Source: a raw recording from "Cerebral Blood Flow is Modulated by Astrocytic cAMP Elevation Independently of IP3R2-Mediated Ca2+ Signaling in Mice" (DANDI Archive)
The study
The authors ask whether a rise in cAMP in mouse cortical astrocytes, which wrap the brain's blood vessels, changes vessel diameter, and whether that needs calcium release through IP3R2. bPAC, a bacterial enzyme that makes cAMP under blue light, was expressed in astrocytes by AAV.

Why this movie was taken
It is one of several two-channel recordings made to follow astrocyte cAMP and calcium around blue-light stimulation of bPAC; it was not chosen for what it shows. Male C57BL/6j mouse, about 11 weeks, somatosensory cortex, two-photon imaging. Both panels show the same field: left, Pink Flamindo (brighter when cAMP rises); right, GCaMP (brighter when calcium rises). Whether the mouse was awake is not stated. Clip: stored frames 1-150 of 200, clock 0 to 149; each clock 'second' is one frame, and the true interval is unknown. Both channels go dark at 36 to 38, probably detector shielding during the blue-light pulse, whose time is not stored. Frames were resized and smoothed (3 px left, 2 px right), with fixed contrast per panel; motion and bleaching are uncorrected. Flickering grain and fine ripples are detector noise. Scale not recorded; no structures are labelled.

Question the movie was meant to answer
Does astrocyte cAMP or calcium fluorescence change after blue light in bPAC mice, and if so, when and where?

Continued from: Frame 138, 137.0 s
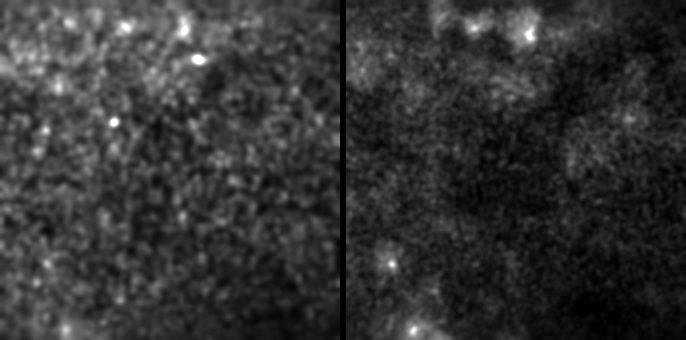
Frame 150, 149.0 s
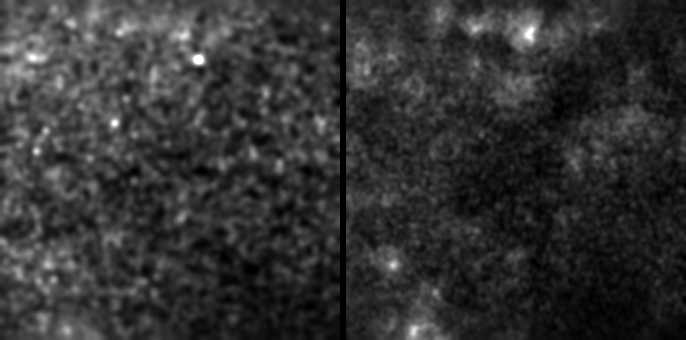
The astrocytes end the clip at rest, without a sustained tissue-wide cAMP or calcium signal. GCaMP holds its upper-edge, lower-left and bottom structures and the right-hand cluster stays diffuse, so no calcium wave or lasting store release appears here. The upper-edge structures and a bottom-edge spot flicker slightly around 141 to 142 s, at most a weak local event. The clearer upper-edge Pink Flamindo spot fades at 139 s, returns at 141 and 147 s and is weak again by 149 s, so it does not support local cAMP accumulation.

A small Pink Flamindo doublet near the upper-left edge is visible in several frames from 143 s to the end, without a clear matching GCaMP rise. The same place has lit up before, so a fixed sensor-filled compartment is likelier than a late local cAMP rise.

The presumed trapped-sensor point and the main left-hand point vary independently, as expected from noise rather than a shared focus shift. What bPAC left behind in these cells by now is undetectable: the brief calcium response after the gap and the small Pink Flamindo elevation that outlasted it have both ended long before. The elongated dark patch at the upper edge has kept its width, so if it is a vessel, no lasting diameter change is seen.

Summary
Cortical astrocytes make cAMP with cyclases and remove it with phosphodiesterases; calcium can leave their endoplasmic reticulum through IP3R2. Here bPAC should add cAMP under blue light. From 0 to 35 s the cells stayed at rest, apart from a brief GCaMP rise at one left-edge site. Both sensors were unreadable at 36 and 37 s, probably during the pulse.

When imaging resumed, calcium was high across the tissue. Mean GCaMP above dark was 1.8 times baseline at 38 s, 2.4 times at 39 s, 1.8 at 40 s, 1.2 at 41 s and at rest by 43 s. Onset was staggered: upper and left tissue led, lower and right tissue followed a frame later. Smaller local calcium events, without a pulse, followed at 49 to 53 s (17% above baseline) and 101 to 104 s (12%). Pink Flamindo brightened with every such event, and a further 5 to 9% rise outlasted the calcium until roughly 60 to 65 s. Otherwise the cells stayed at rest to 149 s.

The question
Calcium: yes. GCaMP rises through most of the field directly after the gap, peaks at the second visible frame and is gone in about five. It is not a focus shift, since the tissue was in register at the peak, sites rose and fell at different times, and a shift of similar size at 99 s changed nothing. All four other bPAC recordings I compared, two from the same mouse and two from other mice, show a rise at the same point, so it is linked to the pulse. In mice without light-sensitive proteins, blue light did not raise astrocyte calcium (PMC5290324). Light-driven Gs-type signalling does so in cultured astrocytes, through adenylyl cyclase and phospholipase C (PMC4169180). Still, no bPAC-free GCaMP control was available, and arousal could contribute if the mouse was awake. Whether IP3R2 is the source cannot be told.

cAMP: not settled. The fast Pink Flamindo rise is about 0.13 to 0.15 of the GCaMP rise, and the ratio is about the same (0.13) in the pulse-free events, so it is mostly GCaMP bleed-through. The slower elevation, in tissue where GCaMP is quiet and also seen in the three other recordings in which I measured it, could be a small cAMP rise. mApple photoswitching could mimic it, although blue light alone changed Pink Flamindo little in cultured cells (PMC5544736), and a one-photon control mouse showed no lasting rise after its pulse. A response inside the gap would be missed.

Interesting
1. Calcium starts at different times in different places, yet no front is seen. This suggests a trigger shared by many cells, perhaps bPAC itself, with local differences in expression or stores. Confidence is moderate for the staggering and low for the cause. Faster imaging in bPAC-free and IP3R2-knockout mice, with a P2Y1 blocker to stop ATP feedback, would test it.

2. A small Pink Flamindo elevation lasts about 20 frames longer than calcium. If it is cAMP, a brief calcium response rides on a longer cAMP signal. Confidence is low to moderate. Repeating the pulse in mice with Pink Flamindo alone, with and without bPAC, would separate cAMP from photoswitching and bleed-through.

3. Several Pink Flamindo points stay in fixed places without GCaMP partners. The mApple-based jRGECO1a collects in lysosomes (PMC4846379), so these may too. I am moderately sure they are real compartments. A LAMP1 marker would tell.

4. The upper-edge GCaMP structures border an elongated dark patch, visible throughout and unchanged in width after the pulse. Endfeet around a vessel could look like this, as could an unlabelled cell body. Confidence is low. A fluorescent dextran in the blood would distinguish them and allow diameter to be measured.

